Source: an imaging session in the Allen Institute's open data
# The long shadow of a short run: inhibitory neurons in the upper layers of mouse visual cortex

This mouse ran rarely, and for about nine seconds at a time. Its visual cortex took most of a minute to get over each run. Inhibitory neurons near the surface sank well below their resting activity and stayed there long after the run had ended, while a deeper, visually driven group subsided from above. As the circuit settled back, a second feature grew: the inhibitory population pulsed three times for each flash on the screen, like a bell that rings loudest when the animal is calm.

Both effects are easy to miss when behaviour is sorted into "running" and "still". Here a still mouse could have two quite different inhibitory circuits, depending on what it had done half a minute earlier.

## The circuit and the experiment

Cortical inhibitory neurons divide their work. Parvalbumin cells restrain the cell bodies of excitatory neurons, and somatostatin cells restrain their dendrites. VIP cells mainly inhibit other inhibitory cells. Layer 1, just under the surface, has its own inhibitory neurons, which sit among the dendritic tips where feedback from other areas arrives. Because these classes also inhibit each other, a change of state can shift inhibition from one source to another.

In this eight-month-old male, inhibitory neurons of all classes carried the fast calcium indicator jGCaMP8s. The recording followed 845 of them for an hour in primary visual cortex, in eight planes from 37 to 310 µm deep, spanning roughly layer 1 and layer 2/3. No cell appeared to be counted in two planes. Their molecular types are unknown here, so any class named below is a guess. Activity is given as percent change in fluorescence (ΔF/F), and differences between such values as points.

The mouse, head-fixed on a wheel, was at an early stage of training in a change-detection task. A grating flashed for 250 ms every 750 ms, 4,800 times. On 225 occasions it turned by 90 degrees, and a prompt lick earned water. For 39 minutes the mouse worked eagerly but impulsively, reporting 85% of changes and also licking at 30% of comparable unchanged flashes. It then largely gave up, and these rates fell to 18% and 1%. It made 28 runs, which filled 7% of the hour. "Rest" below means more than 45 seconds after a run.

## Two groups and a slow see-saw

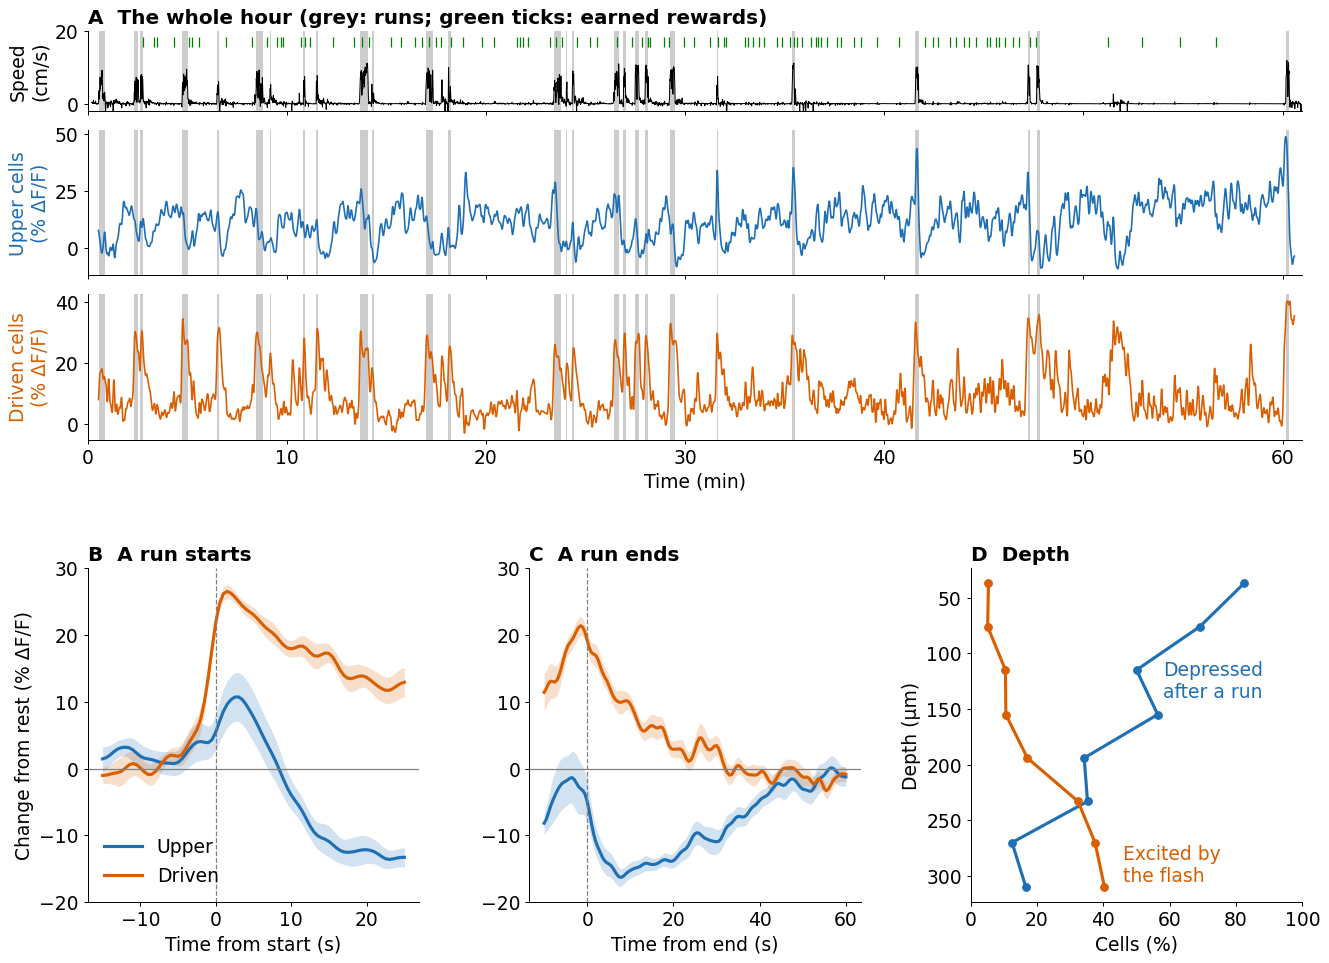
**1. The grating tends to excite deeper cells and suppress superficial ones.** At rest, 75–200 ms into the flash, 21% of cells were excited and 39% were suppressed. In the top three planes (37–115 µm), only 7% were excited and 56% were suppressed. In the bottom three (233–310 µm), 37% were excited and 25% suppressed. Much of the suppression was a brief pause: over 100–400 ms, 44% of cells were excited and 22% suppressed, with the same ordering by depth.

Two groups carry the rest of this account. The *driven cells* are the 160 cells at 155 µm or deeper that were excited early in the flash. The *upper cells* are the 185 cells in the top three planes, out of 285, that were depressed after runs. The grating initially suppressed 72% of these upper cells. The groups are the ends of a gradient and need not be pure types.

The gradient probably reflects which classes live at each depth. Other work finds that parvalbumin and somatostatin cells that respond to gratings are almost always excited, whereas VIP cells and the Lamp5 class common in layer 1 include suppressed members (Bugeon et al., 2022).

**2. A run depresses the upper cells for more than half a minute.** Running itself did the expected thing: 72% of all cells became more active and 12% less. The aftermath was different. Between 5 and 20 seconds after a run, 41% of cells were below their resting level and 20% above it. The depressed share was 82% at 37 µm, against 12% and 17% in the two deepest planes (panel D). Of the 349 depressed cells, 158 had been excited during running.

The driven cells rose as the run began, and afterwards lost half their excess in about 10 seconds. The upper cells rose briefly, then fell through their resting level about 9 seconds after the start (panel B), in long runs usually before the mouse had stopped. They bottomed out 8 seconds after the run ended, 16 points below rest, and were half recovered only at 35 seconds (95% interval about 25–40; panel C). The dip followed all 15 runs that had a clear minute after them, measured in cells picked on other runs.

A cell's response to the grating predicted its fate. The more the flash excited it, the higher it stayed after a run (rank correlation 0.58, and 0.38–0.72 within single planes).

Dilating blood vessels can dim the tissue after a run, but that does not fit the pattern. Upper cell bodies dimmed by 4.4% in raw brightness, the surrounding mesh of fibres (the neuropil) by 1.4%, and other cells in the same planes brightened by 1%. The mouse also fidgeted after runs. Yet at moments when the wheel was still, upper cells averaged 3% in the half minute after a run, against 15% at rest.

Running was not strictly required. One spell of fidgeting near minute 52 depressed the upper cells just as deeply. The likely cause is therefore arousal, which a run announces and which outlasts it. Acetylcholine is a candidate, since cholinergic axons in cortex quieten slowly after walking stops, in step with the pupil (Reimer et al., 2016). Neither was measured here.

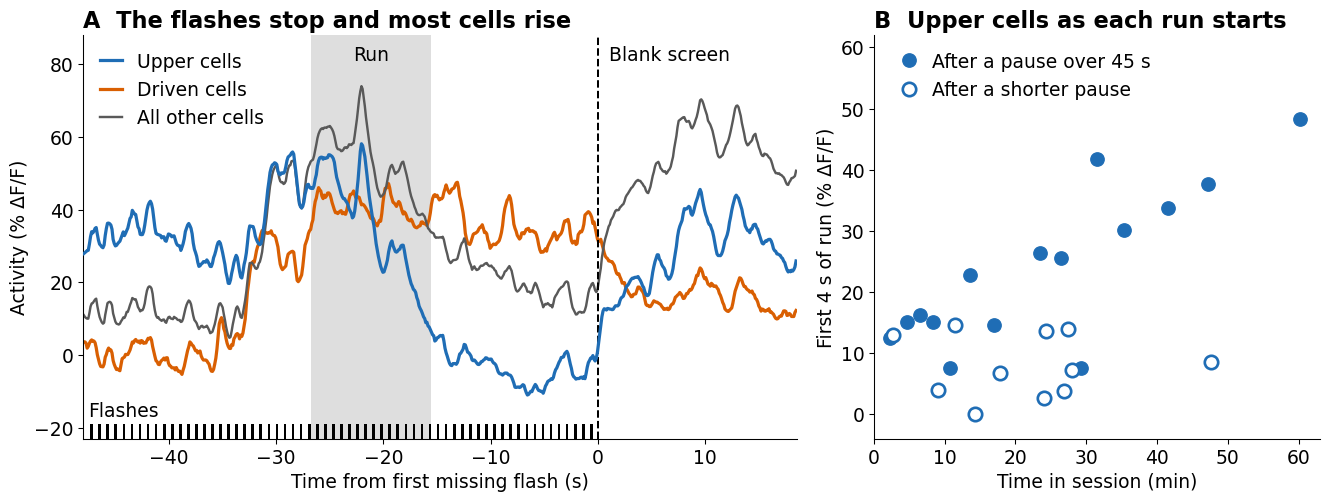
**3. The depression lifted when the flashes stopped.** By luck, the flashes ended 16 seconds after the last run, with the upper cells deep in their trough. They began to climb within a second of the first missing flash. They went from −6% to 23% over the following 2–8 seconds, and 155 of the 185 rose (panel A). At the same delay after 16 other runs, with the flashes continuing, the largest rise was 13 points. The rise was not special to them: the 500 cells in neither group climbed from 16% to 50%. The driven cells instead fell from 34% to 15%, although that fall appears only after correcting for the brightening neuropil.

So the upper cells were not simply exhausted, and the flashes may have been holding them down. But this happened once, and surprise could also explain it: the mouse neither licked nor ran, but it jerked the wheel as the flashes ended. The upper cells were also low (3%) on the blank screen before the task began.

The two groups also opposed each other during long rests, in swings lasting ten seconds or more (correlation −0.60, where time-shifted controls stayed within about ±0.2). Uncorrected fluorescence gave −0.30, while the neuropil around the two groups moved together (+0.70). The slow state carried over between runs as well (panel B). In the first half hour, upper cells reached 8% at the start of runs that came within 45 seconds of the last one, and 16% after longer pauses. That difference was already present before the run began. Later runs, after long rests, lifted them much higher.

My guess is that many driven cells are somatostatin cells, and that they inhibit the upper cells when arousal and visual input coincide. Running is known to boost somatostatin cells mainly during visual stimulation (Pakan et al., 2016). In auditory cortex, they tightly control the sensory responses of layer 1 neurons (Abs et al., 2018). VIP cells are suppressed by familiar images and ramp up when an expected one is omitted (Garrett et al., 2020).

Timing counts against the simplest version of this idea. From flash to flash the two groups fluctuated together (+0.33). Their opposition was strongest with the upper cells trailing by about 1.5 seconds, and the depression outlasted the driven cells' excess. Fast synaptic inhibition alone would not readily do that. A slower messenger, or a shared modulator acting oppositely on the two groups, may be involved.

## Three beats for every flash

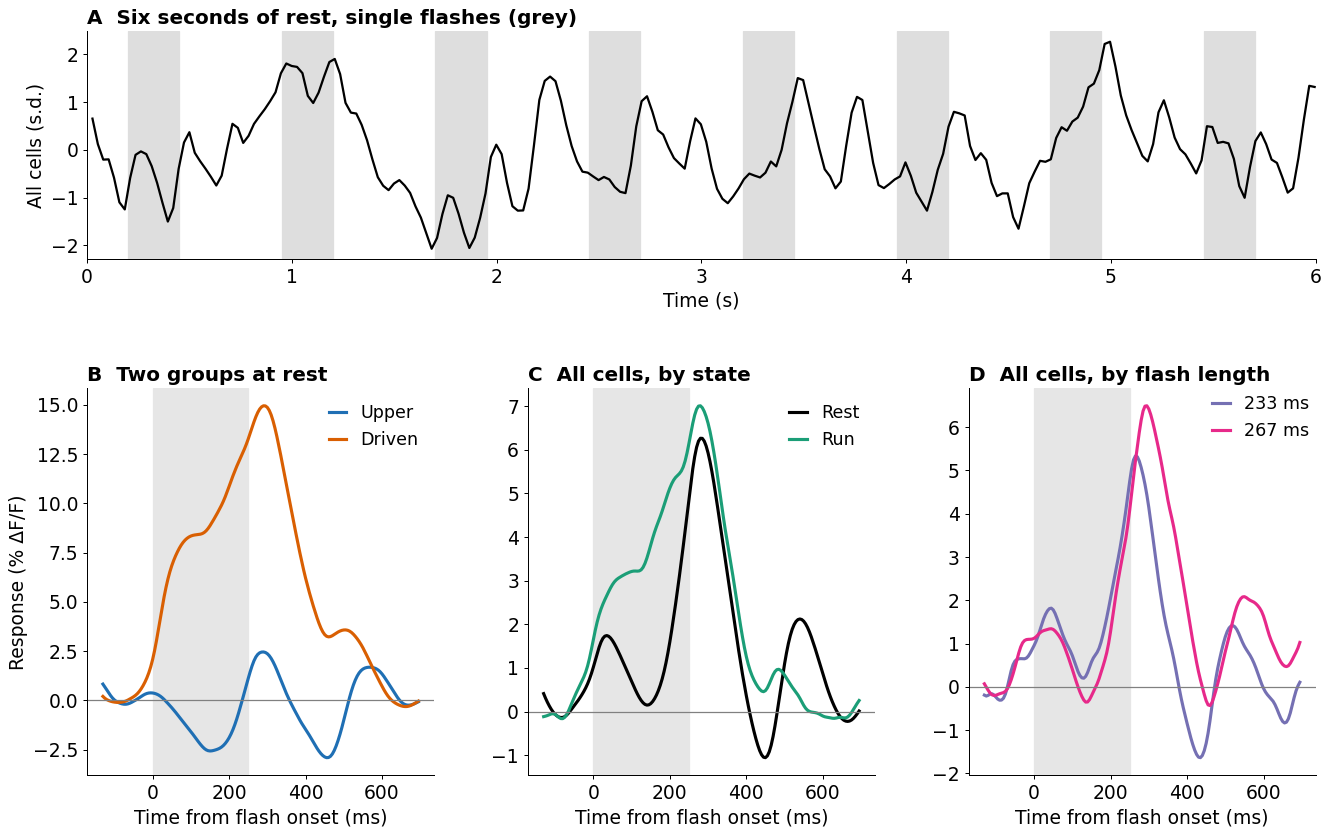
**4. At rest the population pulses at 4 Hz, timed by the edges of the flash.** The screen flashed 1.33 times a second, but the population peaked three times per cycle, about 30, 280 and 540 ms after onset. The middle peak was the largest, and the third came with nothing on the screen. These absolute times are probably a few tens of milliseconds too early, but their spacing is secure. The beats can be seen on some single flashes (panel A).

The ripple was small, about 1.8% in amplitude, but widespread. It was locked to the flashes in 93% of cells, and about half showed three distinct peaks. In 55% it was larger than the modulation at the flash rate itself. The neuropil shared it, yet 71% of cells kept it even when the whole neuropil signal was subtracted. In most driven cells it only put shoulders on one large response. In the upper cells it took the form of two dips, one after the grating appeared and one after it vanished, each followed by a rebound (panel B).

Small irregularities of the display show what sets the timing. Among flashes at rest, 124 lasted 233 ms and 106 lasted 267 ms. The extra 33 ms left the first beat in place, but delayed the peak of the second by 30 ms (95% interval 22–34) and the third by 32 ms (22–46; panel D). Yet the second beat began while the grating was still on, and its rise shifted by only 2 ms, whereas the third moved as a whole. The grating's appearance thus launches the largest beat. Its disappearance cuts that beat short and launches the third.

The probable mechanism is that each edge of the flash sets off a pause, and then a rebound that peaks about a quarter of a second after the edge. This task's timing may happen to suit a resonance of the cortex or its thalamic input. Familiar stimuli are known to evoke oscillations near 5 Hz in mouse visual cortex (Gao et al., 2021), but one session cannot show whether this ringing was learned.

**5. The beat comes last at the surface, and running damps it.** The cells pulsed nearly together, with 80% falling inside a 40 ms window. Within that window their order was repeatable between the early and late session (rank correlation 0.75). In planes imaged at the same instant, cells at 37 µm trailed those at 310 µm by 15 ms, and cells at 76 µm trailed those at 270 µm by 22 ms. This fits activity climbing from the input layers, though slower calcium signals in superficial cells would look the same.

During running the pauses filled in and the three beats merged towards one broad response (panel C). The 4 Hz ripple halved, from 1.8% to 0.9%, and was below its resting size in all 28 runs. Modulation at the flash rate doubled, from 1.5% to 3.0%. The ripple was still only 1.1% in the aftermath and needed about 50 seconds to recover, much as the upper cells did. Both probably reflect one slow return to a calm cortex, in which neurons readily fall silent together and rebound together.

## What the cells say about the task

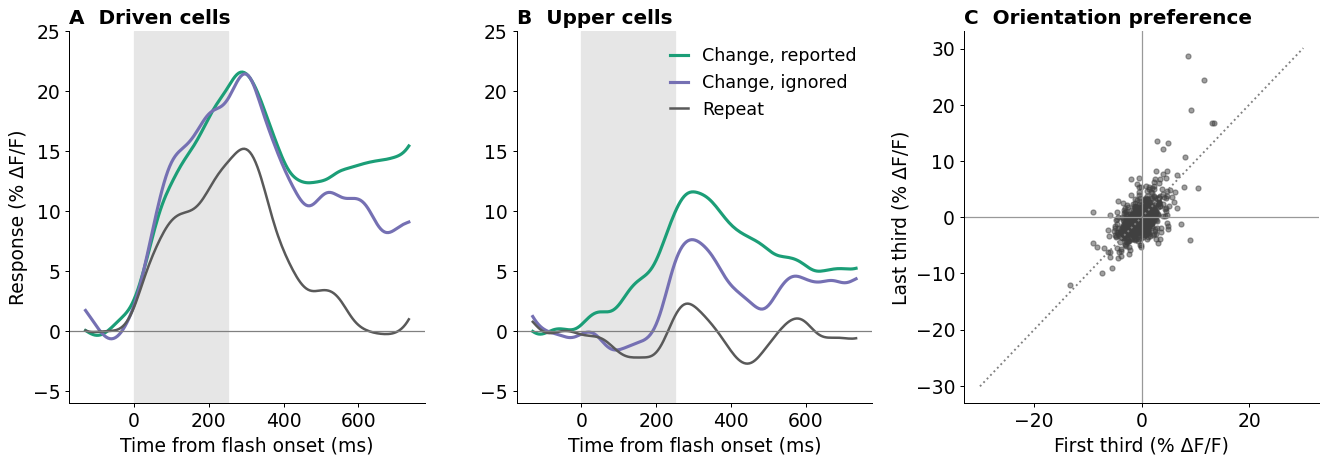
**6. Both groups register a change, but upper cells respond more when the mouse answers.** A change of orientation raised the response of 66% of cells and lowered it in just five cells. The mean response, 0.1–0.4 seconds after onset, grew from 2.3% to 8.8%. Three quarters of the cells that a repeated grating suppressed took part in this increase.

The mouse's loss of interest separated seeing from acting. It reported 97 changes, and late in the session ignored 64 others without licking or moving the wheel. Driven cells responded alike to both, 16.5% and 16.2%, against 10.8% for a repeat (panel A). Upper cells gave 7.5% for reported changes, 2.6% for ignored ones and −0.7% for repeats (panel B). Their gap held within the late session alone (9.2% against 2.6%), where the driven cells' gap was small and uncertain (18.4% against 16.2%). The upper cells' gap also held on trials where the lick came only after the measured response. Cells in neither group showed a similar gap (9% against 5%).

The driven cells probably inherit a fresh, unadapted visual signal from their excitatory neighbours. The upper cells seem to add a signal of alerting or preparing to move, and they also rose a little, to 2.2%, on flashes that drew a false lick. Unmeasured face movements could contribute, so this need not be a decision signal.

The mouse's failures were not failures of this circuit to see. The new orientation could be read from the population on 99% of reported changes and 98% of missed ones. Nor did the slow state explain them. Once the trend over the hour was removed, neither group's activity nor the strength of the beat before a change predicted the answer (correlations no larger than 0.12 in size).

**7. Preferences are weak but last the hour.** A quarter of the cells (24%) distinguished the two orientations: 14% in the top three planes and 37% in the bottom three. Their typical preference was only about a fifth of their flash-to-flash variability. Together, however, the cells identified the orientation of 87% of held-out repeated flashes. Accuracy hardly differed between running, aftermath and rest (89%, 87% and 88%).

Of 69 cells with a clear preference in the first third of the session, 63 leaned the same way in the last third. Across all cells, early and late preferences correlated at 0.61 (panel C, where each dot is one cell's response difference between orientations). Splits that ignored time gave 0.71, so drift was slight at most.

Unexpectedly, 179 cells distinguished two gratings of the same orientation, one turned 180 degrees from the other, and 162 of them favoured the same one, as did the neuropil. Only 39 cells did so for the other orientation. Such a turn presumably shifts the light and dark bars. Inhibitory cells that pool inputs from one small patch of the visual field would then share a bias for whichever bar covers it. Some of their apparent orientation preference may have the same origin.

**8. Without a stimulus, the partnerships persist but no beat was seen.** The screen was blank for only about 20 seconds at each end of the session. Pairs of cells that fluctuated together then also tended to do so during the task, once the average flash response was removed. The two patterns correlated at 0.43, against zero for shuffled data and 0.71 for equally short samples of the task. Similarity of the cells' average flash responses said little about these spontaneous partnerships (about 0.1). Shared input related to the animal's state probably binds them more than shared visual preference does.

The cells showed no 4 Hz peak in either blank period. The mouse was not fully calm in either, so spontaneous ringing during deep rest remains possible.

## What to take away

In this one mouse, inhibition in the upper cortex had a memory of about a minute. A calm cortex had active superficial inhibitory cells and rang after each edge of the stimulus. A run first raised most inhibitory cells, then left the superficial ones depressed while deeper, visually driven cells subsided, and the ringing stayed weak throughout. Information about the grating survived the shift almost untouched.

If the guesses about cell type are right, each bout of arousal hands control of excitatory dendrites from layer 1 cells to somatostatin cells, and control is handed back slowly. Identifying these same cells by their genes, and blanking the screen at chosen times after a run, would test that directly.

